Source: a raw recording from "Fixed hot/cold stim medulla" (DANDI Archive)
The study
Live larval zebrafish are imaged by two-photon microscopy while the water flowing past them is warmed and cooled, to ask how neurons of the medulla represent hot and cold stimuli.

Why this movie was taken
It is one of many recordings; planes through the hindbrain were recorded one after another, each during its own run of the temperature sequence. This is plane index 0 of fish 71 (6 days old, nac -/-; Elavl3-H2B:GCaMP6s), aimed at the medulla; neighbouring regions may be included. The calcium indicator sits in neuronal nuclei: each small spot is a nucleus, brighter when its neuron is active. One grey panel, 171 frames, each a 6.3 s average (15 raw frames), 0-1068 s; 0.893 µm per pixel. Approximate water temperature: 24 °C at the start; cooling to 21 (49-82 s); stepwise warming to 24, 28 and 31 (93-236 s); cooling to 21 (316-432 s), drifting to 19; warming to 24 (509-559 s), drifting to 25, then to 30 (640-680 s); cooling to 26 (742-825 s) and 20.5 (884-940 s); warming to 26 (981-1019 s). Averaging hides fast events. Motion and bleaching are uncorrected, focus can drift, fine speckle is photon noise, contrast is fixed, and the view may be rotated or mirrored. It was not chosen for its content and may be uneventful.

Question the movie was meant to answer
Does the activity of neurons in this plane change with water temperature, and if so, which ones, where and when?

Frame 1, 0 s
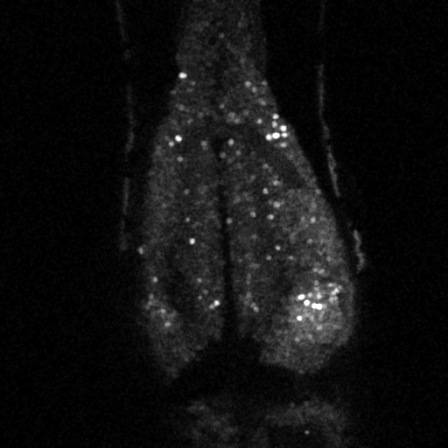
The medulla is the hindbrain region where temperature signals from head and body can be turned into swimming commands. In other larval zebrafish work, trigeminal thermosensory neurons feed hindbrain circuits containing heat-excited and heat-suppressed cells, some tracking temperature itself and others its rate of change. Here, H2B holds GCaMP6s in neuronal nuclei, so calcium entering during spiking brightens the nucleus with a lag of seconds. Cooling and warming will test which cells respond, and whether they follow level, direction or neither.

The hindbrain's two halves flank a dark midline cleft, probably part of the fourth ventricle, and narrow toward what is probably the spinal cord. At the broad, presumably rostral end, a dark gap separates them from fainter tissue, perhaps cerebellum or midbrain.

At 24 °C, before any stimulus, most neurons have low calcium and form a dim mosaic, while a sparse set is bright. These cells concentrate in one rostrolateral lobe and along the caudolateral margin on the same side; their counterparts opposite are fewer and dimmer. Tilt of the plane could produce that asymmetry. The bright cells may be tonically active, but one frame cannot separate this from high indicator expression or a passing burst, so they provide a baseline rather than evidence of temperature coding.

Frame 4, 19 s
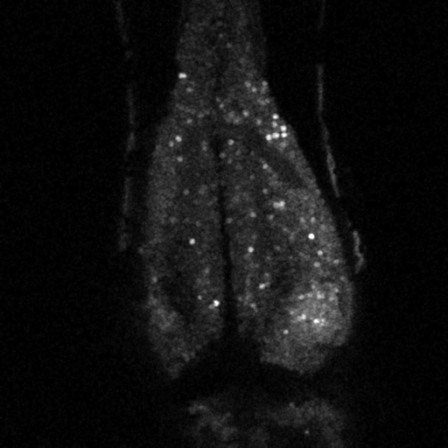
The hindbrain is spontaneously active at a constant 24 °C, and individual neurons change state within seconds without a thermal cue. The brightest nuclei of the rostrolateral lobe fade progressively over 19 s, as expected when a burst ends and nuclear calcium clears; much of that cluster's initial brightness was therefore transient. The start of laser scanning may have triggered the burst, but its onset was not recorded.

Other neurons switch on as these fade. A lateral nucleus caudal to the lobe brightens by 13 s and stays bright, a more medial one rises between 13 and 19 s, and different nuclei in the lobe are bright by 19 s. The caudolateral group and a nucleus beside the midline hold steady, which makes a large focus shift unlikely, though a small local one could contribute. Their steadiness fits tonic firing or high indicator expression. Any temperature response must stand out from this ongoing turnover.

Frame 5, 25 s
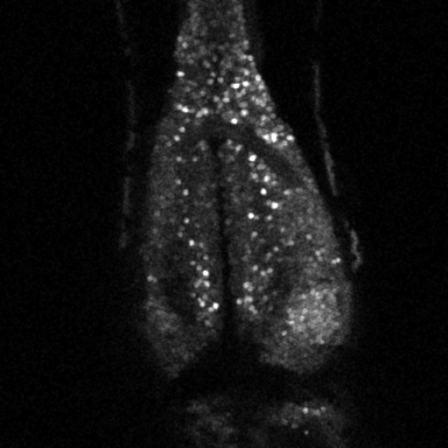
Many hindbrain neurons become active together within one 6 s average, far beyond the earlier cell-by-cell turnover. Nuclei brighten across the caudal hindbrain toward the cord, in longitudinal bands flanking the midline on both sides, in the rostrolateral lobe and in a small row across the rostral gap. The water is still at 24 °C, and cooling starts only at about 49 s, so this is not a response to the programmed stimulus.

The caudal hindbrain also narrows and shifts sideways, while the rostral outline barely moves. A spontaneous swim or struggle probably explains both: active motor circuits, perhaps with sensory feedback, while trunk muscle pulls on the brain. In other larval zebrafish work, hindbrain motor and premotor cells form similar longitudinal columns.

Caudally, displacement may have brought different nuclei into the plane, so the rearranged caudolateral group cannot be followed cell by cell. Rostrally, where tissue held still, brightening more securely reports calcium. Later temperature responses must be separated from such movement-linked bouts.

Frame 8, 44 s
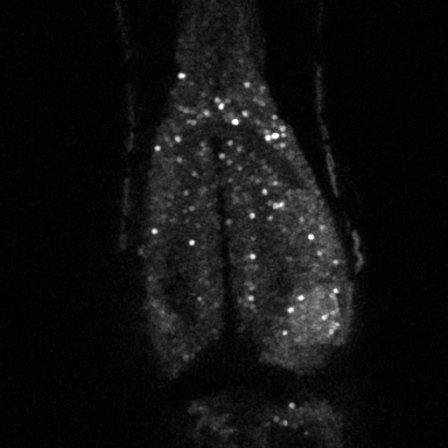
The hindbrain is recovering from the spontaneous bout, still at 24 °C and before cooling begins. The caudal hindbrain widens back by 31 s and then stays nearly in place, supporting a brief movement. Nuclear calcium declines more slowly: most caudal neurons dim between 31 and 38 s, and the longitudinal bands beside the midline are largely quiet by 44 s. That lag fits slow nuclear calcium clearance and GCaMP6s decay, perhaps with some continued firing. Caudally, nuclei leaving the plane as the tissue returned may contribute to the early loss.

Not every neuron follows this decay. A caudolateral pair, a midline-side caudal nucleus and one at the opposite caudal edge remain bright through 44 s, so they are probably tonically active or highly expressing. Scattered neurons in the rostrolateral lobe instead brighten from 31 s, after the bands peaked. They may carry delayed sensory or post-movement signals, or simply ongoing turnover; one bout cannot tell.

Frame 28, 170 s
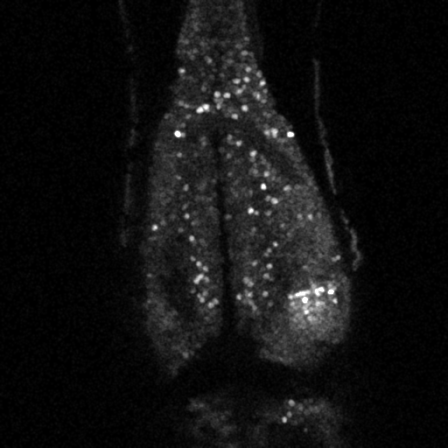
Different populations of hindbrain neurons become active as the water cools and then warms. Early in cooling the rostrolateral lobe is quiet, while satellites of the caudolateral pair brighten to about 69 s, then fade as cooling deepens. From 75 s the lobe and cells across the rostral gap rise, peaking near 21 °C at 88 s. The longitudinal bands stay dim, so this is unlike the 25 s bout and could be cold-related. A midline-side neuron bright since 38 s is lost at 88 s. The lobe quiets by 126 s as warming proceeds.

At steady 23.6 °C a bilateral bout then begins: by 138 s bands and caudal hindbrain brighten as caudal tissue narrows, and the bands peak at 144 s. The lobe is already active again at 132 s, and a tight row along its caudal border stands out by 151 s. During further warming both bands fire again by 170 s with renewed caudal narrowing. Warming may promote swimming, but the first of these two bouts came while temperature was level.

The brain slides roughly 3 µm caudally between 88 and 126 s. The caudolateral pair dims over the same period, so its fading is as likely a changed plane as reduced firing.

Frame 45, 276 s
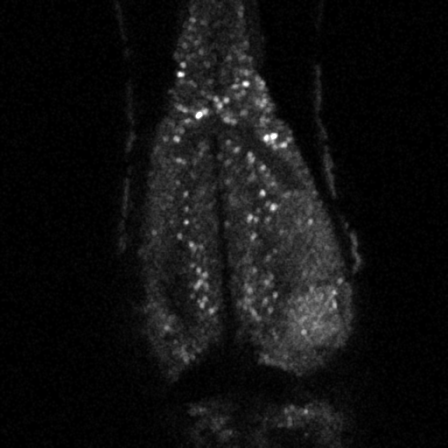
As the water warms to about 31 °C and then holds there, the hindbrain produces repeated movement-linked events and the rostrolateral lobe fires in volleys rather than following temperature smoothly. Weaker band activity recurs at about 182, 220, 239 and 264 s. The lobe's border row peaks at 188 s and many lobe nuclei fire at 226 s, each one frame after a band event, which fits bout-linked input. Other volleys, as at 258 s, have no such clear precedent, so recurrent local excitation also remains possible. Activity in warmth means the late-cooling lobe response was not cold-specific. A few counterparts in the opposite lobe join by 239-258 s.

At 276 s the longitudinal bands brighten more strongly on both sides along with the caudal hindbrain, and the tissue shifts rostrally by about 2 µm. This is probably a larger movement bout. So many band events within 110 s of warming and warmth suggest heat-promoted motor drive. The lobe looks quiet at that moment, but its nuclei are blurred or out of plane, so suppression is unproven. The caudolateral pair, dim at 126 s, is brighter from 188 s but still varies as the tissue moves.

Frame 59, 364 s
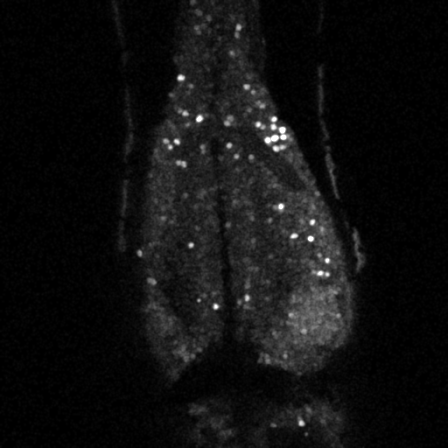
Cooling from about 31 °C coincides with recruitment of a compact caudolateral group of neurons. At 320 s only its bright pair and a few dimmer neighbours stand out. Adjacent nuclei rise by 333 s, and about ten are bright by 352 s and still bright at 364 s. The sustained build-up looks unlike a brief bout. Several of the same positions were bright at 0 s and again early in the first cooling, at 57-69 s, so this repeats. The water is then probably still above the starting 24 °C, so these cells may signal falling temperature, or loss of heat, rather than absolute cold. The opposite margin strengthens more weakly. The brain slides about 2-3 µm rostrally during this cooling, so temperature-driven focus change could add nuclei.

Motor-linked activity takes the opposite course. The bands fade by 289 s, fire again at 295 and 314 s in steady warmth, and fall silent from 320 s as cooling starts. Two lateral neurons brighten by 308 s and persist, so cooling did not start them. The rostrolateral lobe fires along its caudal border around 295-333 s and is quiet by 364 s, while neurons just caudal to it stay bright.

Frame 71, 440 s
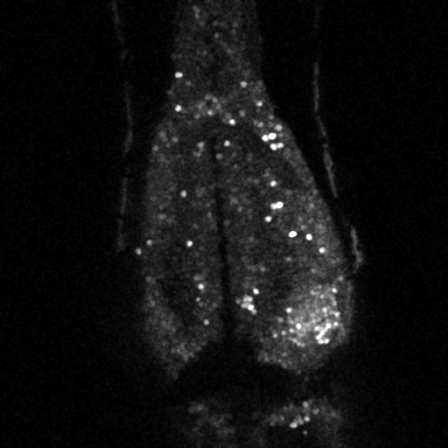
Late cooling again recruits the rostrolateral lobe together with neurons across the rostral gap, as near 21 °C in the first cycle. The lobe is mostly quiet at 377 s. Scattered nuclei rise by 396 s, and more join through 415 s and stay active to 440 s, while the cells across the gap build up in parallel. This repetition strengthens a link to cold or prolonged cooling, although the lobe's volleys in warmth still argue against cold specificity. Its sustained activity suggests continuing excitatory drive. The opposite lobe stays weak, perhaps because of plane tilt. The longitudinal bands remain silent, so no bout accompanies this recruitment.

A compact cluster beside the midline, just medial to the lobe, becomes prominent by 427 s, so recruitment is staggered.

The caudolateral group is brightest near 380 s, keeps about ten bright nuclei to 427 s while some dim, and thins to about six by 440 s, when cooling is ending. That could mean suppression by cold, adaptation or sensitivity to cooling rate, but the brain also slides about 2 µm caudally between 427 and 440 s, so a changed focal plane may explain part of it. New nuclei near the end of the cleft by 415 s carry the same doubt.

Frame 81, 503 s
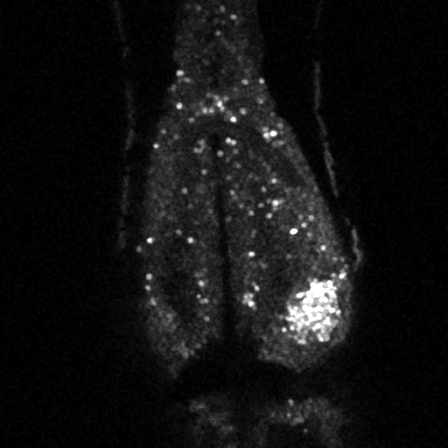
Nearly the whole rostrolateral lobe fires together at 503 s, its strongest volley in the intervals examined so far. Through cold holding near 19-21 °C it stays moderately active with turnover: the bright rostral-edge row fades by 471 s while other nuclei take over. Between 490 and 503 s, dozens of densely packed nuclei then brighten. Such abrupt, near-complete recruitment suggests strong shared input or recurrent excitation, possibly onto cerebellar granule cells, given the packing. The steady outline argues against a large focus shift.

Warming starts only around 509 s, so on the approximate timing this is not a clear warming response; prolonged cold or a spontaneous volley fits better. The opposite lobe gains only a few marginal nuclei. Its resting glow is less than half as bright, as expected if this plane only grazes it, so true one-sidedness is unproven.

Other populations diverge. Cells across the rostral gap dim, so they do not simply track the lobe. Several lateral neurons fade by 503 s, the caudolateral group thins further, and a midline-side neuron recruited by 459 s persists. Modest new brightening near the caudal midline occurs without any activity in the longitudinal bands, so it is not a typical bout.

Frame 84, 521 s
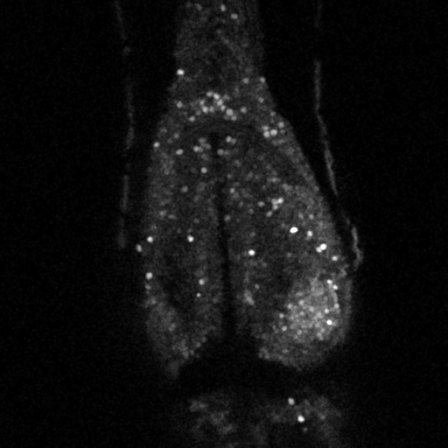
The rostrolateral lobe's volley ends and its neurons return toward rest as warming begins. Its rostral part is already dimmer by 509 s, while the caudal portion stays bright longer. By 521 s only scattered nuclei stand out over a weak residual glow. This graded fall fits firing that stopped followed by slow nuclear calcium clearance. Because it starts at about the onset of warming, the volley probably ended on its own, although warming could have hastened the loss of drive. The cluster medial to the lobe fades with it, which suggests shared input.

Other neurons switch on. Just caudal to the lobe, a lateral nucleus rises by 509 s and is dimming by 521 s; a second brightens by 515 s, and two nearer the lobe by 521 s. Two cells across the rostral gap also rise. These may respond to early warming, but the first is almost too early. The long-bright lateral and midline-side neurons persist and the tissue stays still, so focus drift is an unlikely cause.

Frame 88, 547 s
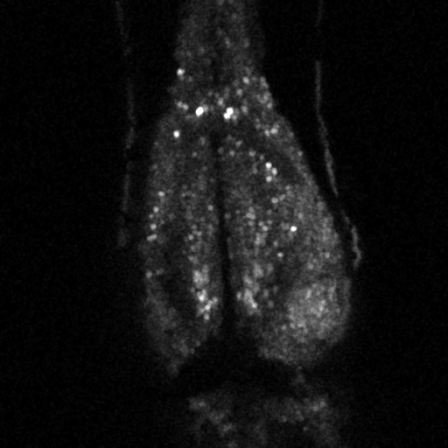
Warming quiets much of the cold-period activity, and then the hindbrain enters another bilateral bout. The lobe's volley decays to a faint glow by 540 s, and the cells across the rostral gap fade. The midline-side neuron that persisted through the cold hold drops out between 528 and 540 s, as if warming removed its drive. Yet it was also bright at 24 °C from 38 s and was lost near 21 °C at 88 s, so it does not simply report cold. One long-bright lateral neuron beside the lobe persists.

Near the caudal end of the cleft, neurons on one side brighten by 528 s and on the other by 534 s, and both stay bright through 547 s. They may respond to warming or ramp before movement, but the brain slides roughly 2 µm caudally as warming proceeds, which could expose them.

Between 540 and 547 s both longitudinal bands fire, most densely in paired rostral clusters, with a lateral row on the opposite side and caudal neurons, and part of the caudal hindbrain narrows. No band bout occurred from 320 s until now, through the whole cooling and cold hold. Its return during rewarming supports temperature-dependent motor drive, although the 25 s bout needed no warming.

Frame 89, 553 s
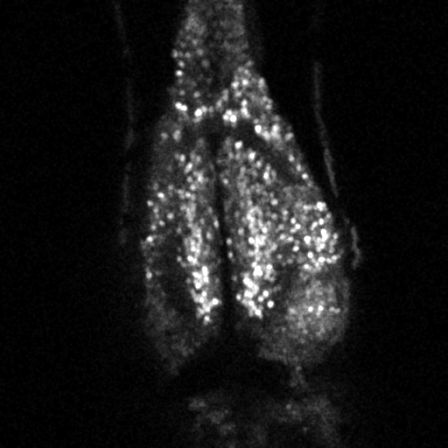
The hindbrain's bout escalates within one 6 s average into the broadest activation examined so far. At 547 s, calcium was high mainly in the paired rostral clusters. By 553 s, neurons are bright along both longitudinal bands, through the caudal hindbrain and in the lateral field just caudal to the rostrolateral lobe, including its border row. This could be rostral premotor cells driving caudal ones, but averaging and slow nuclear calcium make the order uncertain.

The caudal hindbrain narrows again, supporting a strong swim or struggle. Some nuclei probably entered the plane: the trio beside the band is no longer recognisable. The rostral outline holds, so most brightening there is probably calcium.

The lobe itself gains only a few bright nuclei, separating its 503 s volley from this motor-linked pattern. Its caudal neighbours may carry sensory feedback or warming input. The water is only near 24 °C, so warmth itself need not be the trigger: rising temperature or release from cold fits better, though coincidence remains possible.

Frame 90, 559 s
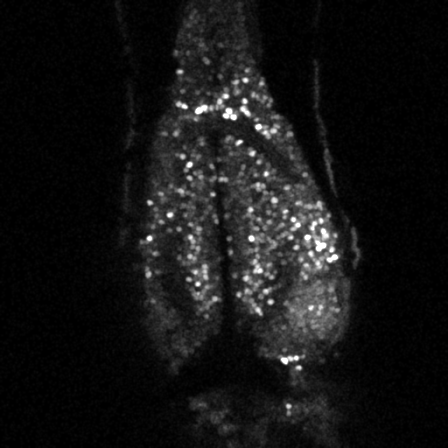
The bout is ending, and the populations it recruited recover at different rates. Neurons of both longitudinal bands lose much of their brightness within 6 s, although many nuclei in the paired rostral clusters keep residual calcium. The caudal hindbrain widens back, consistent with the movement ending, and its neurons dim except around the end of the cleft. Nuclei returning to their usual plane may make this fall look faster than calcium clearance alone.

The lateral field caudal to the lobe behaves differently: its most lateral neurons stay as bright or brighten further. They are probably still firing, which fits delayed sensory feedback or a warming signal better than motor drive.

A tight row of about five neurons at the lobe's rostral edge switches on abruptly, with two cells across the gap, while the surrounding lobe barely changes. Stable neighbouring tissue favours calcium over drift. A similarly placed row was active during the cold hold, so if these are the same cells, they do not report cold alone; post-movement input is possible.

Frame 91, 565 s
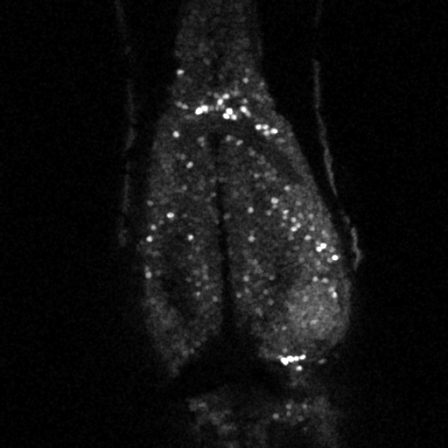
The movement-linked activity has now largely ended, leaving a few neuron groups active as the water holds near 24-25 °C. Neurons of both longitudinal bands fall close to resting calcium, with only a faint residue in the paired rostral clusters, and the far caudal hindbrain quiets too. The outline stays in place, so this loss is mostly falling calcium rather than nuclei leaving the plane.

Most of the lateral field caudal to the lobe also dims, keeping a bright lateral pair, a marginal cell and a short chain medial to them. Its activity therefore outlasted the bands' by only about one frame, which fits brief delayed feedback better than the sustained warming signal I allowed at 559 s.

Neurons around the end of the cleft stay bright. They were already active by 528-534 s, so they probably have a drive separate from the bout, perhaps warmth-related. The lobe's rostral-edge row also persists and strengthens, so it is firing beyond a momentary post-movement pulse, while the lobe behind it stays quiet.

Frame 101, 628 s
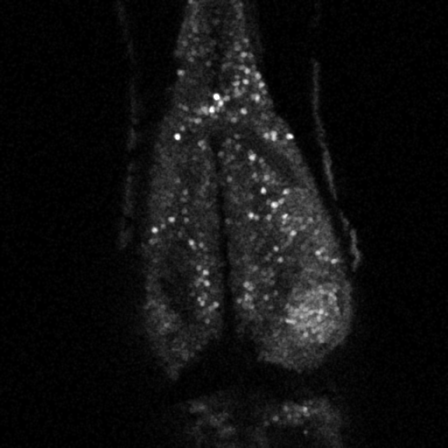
While the water holds near 25 °C, the hindbrain settles over about 40 s and then enters another bout. The lobe's rostral-edge row is silent by 578 s, so its firing was brief. Neurons around the end of the cleft fade more gradually, leaving only a few bright by 609-616 s. That outlasts typical nuclear calcium clearance, so their firing probably wound down, as in an adapting response to the earlier warming or slow recovery from the bout. A few scattered neurons on both sides stay bright throughout, suggesting tonic activity.

By 628 s the paired rostral clusters, parts of the longitudinal bands and the caudal hindbrain brighten while caudal tissue narrows, the movement-linked signature seen before; some caudal nuclei may be new to the plane. Many neurons in the rostrolateral lobe also fire, though one nucleus there and two just caudal were already bright at 616 s.

This bout precedes the next warming at about 640 s, weakening my suggested link between bouts and rising temperature.

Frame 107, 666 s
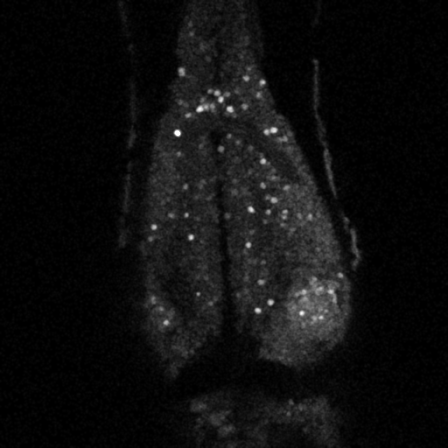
The hindbrain runs through two bouts within 25 s, one before warming and one about 13 s into it. After 628 s the longitudinal bands and caudal neurons quiet by 641 s; at 653 s the paired rostral clusters and caudal neurons fire again as caudal tissue narrows, then fade by 660 s. Warming may have advanced the second bout, but the first shows it is not required.

Neurons along the lobe's caudal border brighten one frame after each bout, modestly at 635 s and intensely at 660 s, then dim. This repeated order suggests delayed sensory feedback or a copy of the motor command. Tissue returning to plane may contribute, but at 660 s the row far exceeds its brightness at 647 s.

Other neurons outlast the bout: nuclei inside the lobe bright from 641 s, two just medial to it from 653-660 s, and a cluster around the cleft's caudal end. That cluster also stayed active during the previous warming, so it is a candidate for a warming signal. In both warmings, however, the brain slid a few micrometres caudally, which could bring those nuclei into the plane.

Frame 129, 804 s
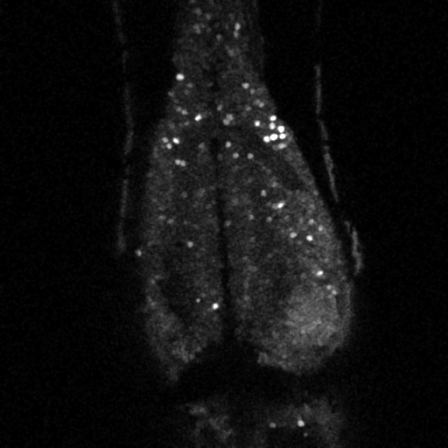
Cooling from about 30 °C again recruits the compact caudolateral neurons, the clearest repeated temperature-linked response so far. Only the familiar pair is strongly bright at 760 s, 18 s into cooling. Several adjacent nuclei join by 773 s and stay bright at 804 s, closely matching the first cooling from 31 °C. The water is still probably near 27 °C, above the starting 24 °C, so these cells more likely signal falling temperature or heat loss than absolute cold. The opposite margin again responds more weakly. The brain moves no more than about 2 µm over this recruitment, though it lies slightly rostral, as in earlier cooling, so a focus contribution remains possible.

Neurons around the cleft's caudal end stay active through the warm hold and thin by 779-804 s. That fits a warm-related signal, although some were also seen during earlier cooling.

The lobe fires a dense volley at 710 s in steady warmth, without strong band activity, and stays active to 729 s. At 735 s both bands and caudal neurons fire as caudal tissue shifts; the lobe dims only in that frame and is bright again at 741 s, so displacement probably hid it. The paired rostral clusters quiet by 748 s, then fire again in another bout at 760 s, and are quiet by 804 s.

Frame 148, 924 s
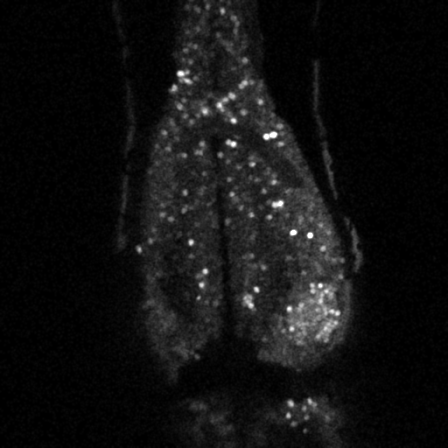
Deep cooling recruits the rostrolateral lobe and cells across the rostral gap for the third time, the strongest evidence so far for a cold-linked response. These populations are mostly quiet through the hold near 26 °C. The cells across the gap and the lobe's medial cluster rise by 905 s, with a few neurons beside the opposite midline; the lobe becomes dense with bright nuclei by 911-924 s. The medial cluster does not trail the lobe this time, so their order is not fixed.

The caudolateral group stays active through the hold, while temperature still drifts slowly down, then thins to mainly its pair by 924 s as cooling continues. Falling temperature alone therefore does not explain it. Nor does tuning to intermediate temperature, because the group was silent at 24-25 °C after the earlier rewarming. A signal of cooling from warmth that adapts, or that deep cold suppresses, fits better. It was bright and dim at similar tissue positions, so drift alone is insufficient.

Two neurons near the cleft's caudal end fire strongly from 823 to 867 s, then fade. A diagonal caudal chain emerges by 886 s, and neurons at the opposite caudal margin join by 905 s. Similar cells appeared in the earlier deep cooling, so they may be cold-recruited, although temperature-linked focus drift could also expose them.

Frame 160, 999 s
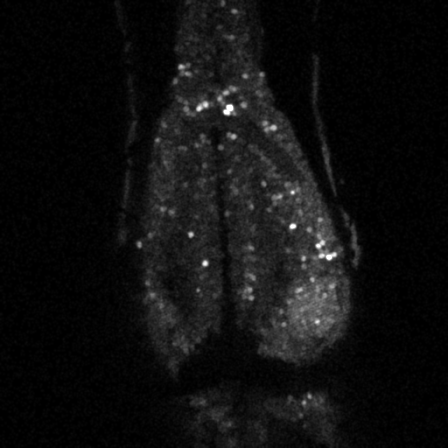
Sustained cold holds the cold-linked populations active, and around the start of warming, at about 981 s, most of them quiet. Lobe neurons keep firing with turnover through 974 s, thin by 986 s and leave only a diffuse glow by 999 s. The medial cluster strengthens from 936 s, stays bright to 986 s, then dims. Cells across the rostral gap dip around 955-967 s but are active to 986 s and mostly lost by 999 s, so they largely follow the cold here. A midline-side neuron recruited by 936 s remains bright to 986 s and is nearly gone at 999 s, repeating the first long cold hold. Its loss near 21 °C in the first cooling still argues against a simple cold signal.

A tight group just caudal to the lobe switches on by 986 s and intensifies by 999 s. No bilateral band bout is evident, so it need not follow a bout; early-warming input is a stronger candidate. Two neurons near the cleft's caudal end also become bright, while the caudal chain and cordward neurons fade. The brain slides about 4-5 µm caudally between 967 and 999 s, close to a nuclear diameter and the largest drift so far, so a changed plane may explain some losses and some arrivals.

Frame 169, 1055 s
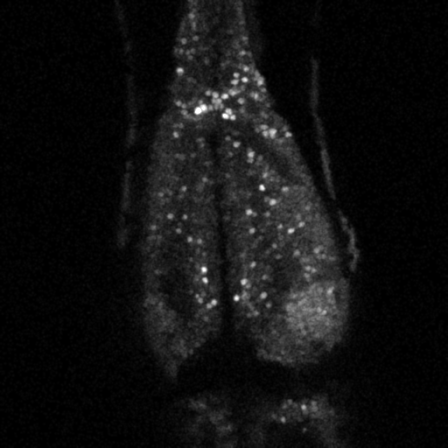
Warming ends near 26 °C with the cold-linked populations still quiet and a bright core of neurons around the cleft's caudal end. More nuclei join there between 1024 and 1037 s, and most remain bright at 1043 s after motor-linked activity subsides. This third association with warming suggests a warm-related component. It is weak evidence, however, because fast warming carries the brain about 8 µm caudally by 1005-1018 s, more than a nuclear diameter. The caudolateral pair fades over this time, as expected of cells leaving the focal plane, and other nuclei must have entered it.

The tight group caudal to the lobe dims at 1005 s and is mostly quiet by 1018 s. Brief warming-onset input or adaptation fits, but these cells too may have left the plane. At 1005 s, cordward neurons brighten without strong paired rostral clusters, so caudal and rostral activity can probably separate.

Both paired clusters fire at 1030 s, fade by 1043 s and fire again at 1055 s as caudal tissue narrows, indicating two probable movements. They are the first clear band bouts since 760 s, so none occurred through the intervening cooling and cold hold. No strong border-row volley follows the 1030 s event, so delayed feedback there is not obligatory. The lobe remains a diffuse glow with few strongly active nuclei.

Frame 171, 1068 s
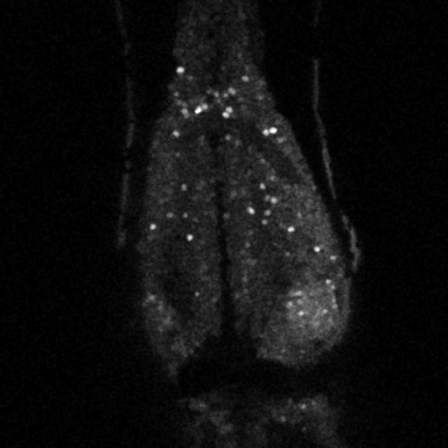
The hindbrain recovers from its last recorded bout, probably near 26 °C. The paired rostral clusters lose most of their calcium by 1062 s and are nearly silent by 1068 s. Cordward neurons fade as the caudal tissue widens back, so clearance and nuclei leaving the plane both contribute. The caudolateral pair reappears sharply bright within one frame of that return, more likely refocused than newly active.

A few lobe nuclei brighten at 1062 s, then dim, as do cells across the rostral gap; this fits weak post-bout input. A core around the cleft's caudal end outlasts the bout, though it thins without clear cooling, so it is at most partly warm-related.

Over the recording, deep cooling recruited the lobe and cells across the gap three times, the best-supported temperature response, with the medial cluster joining fully in the two longer coolings. The caudolateral group built up in both coolings from 30-31 °C and more briefly early in the first cooling. Band bouts kept mainly to warming and warmth. None of these is exclusive to those conditions, and the brain's drift with changing temperature, spontaneous volleys and few repeats leave cell-level tuning unproven.

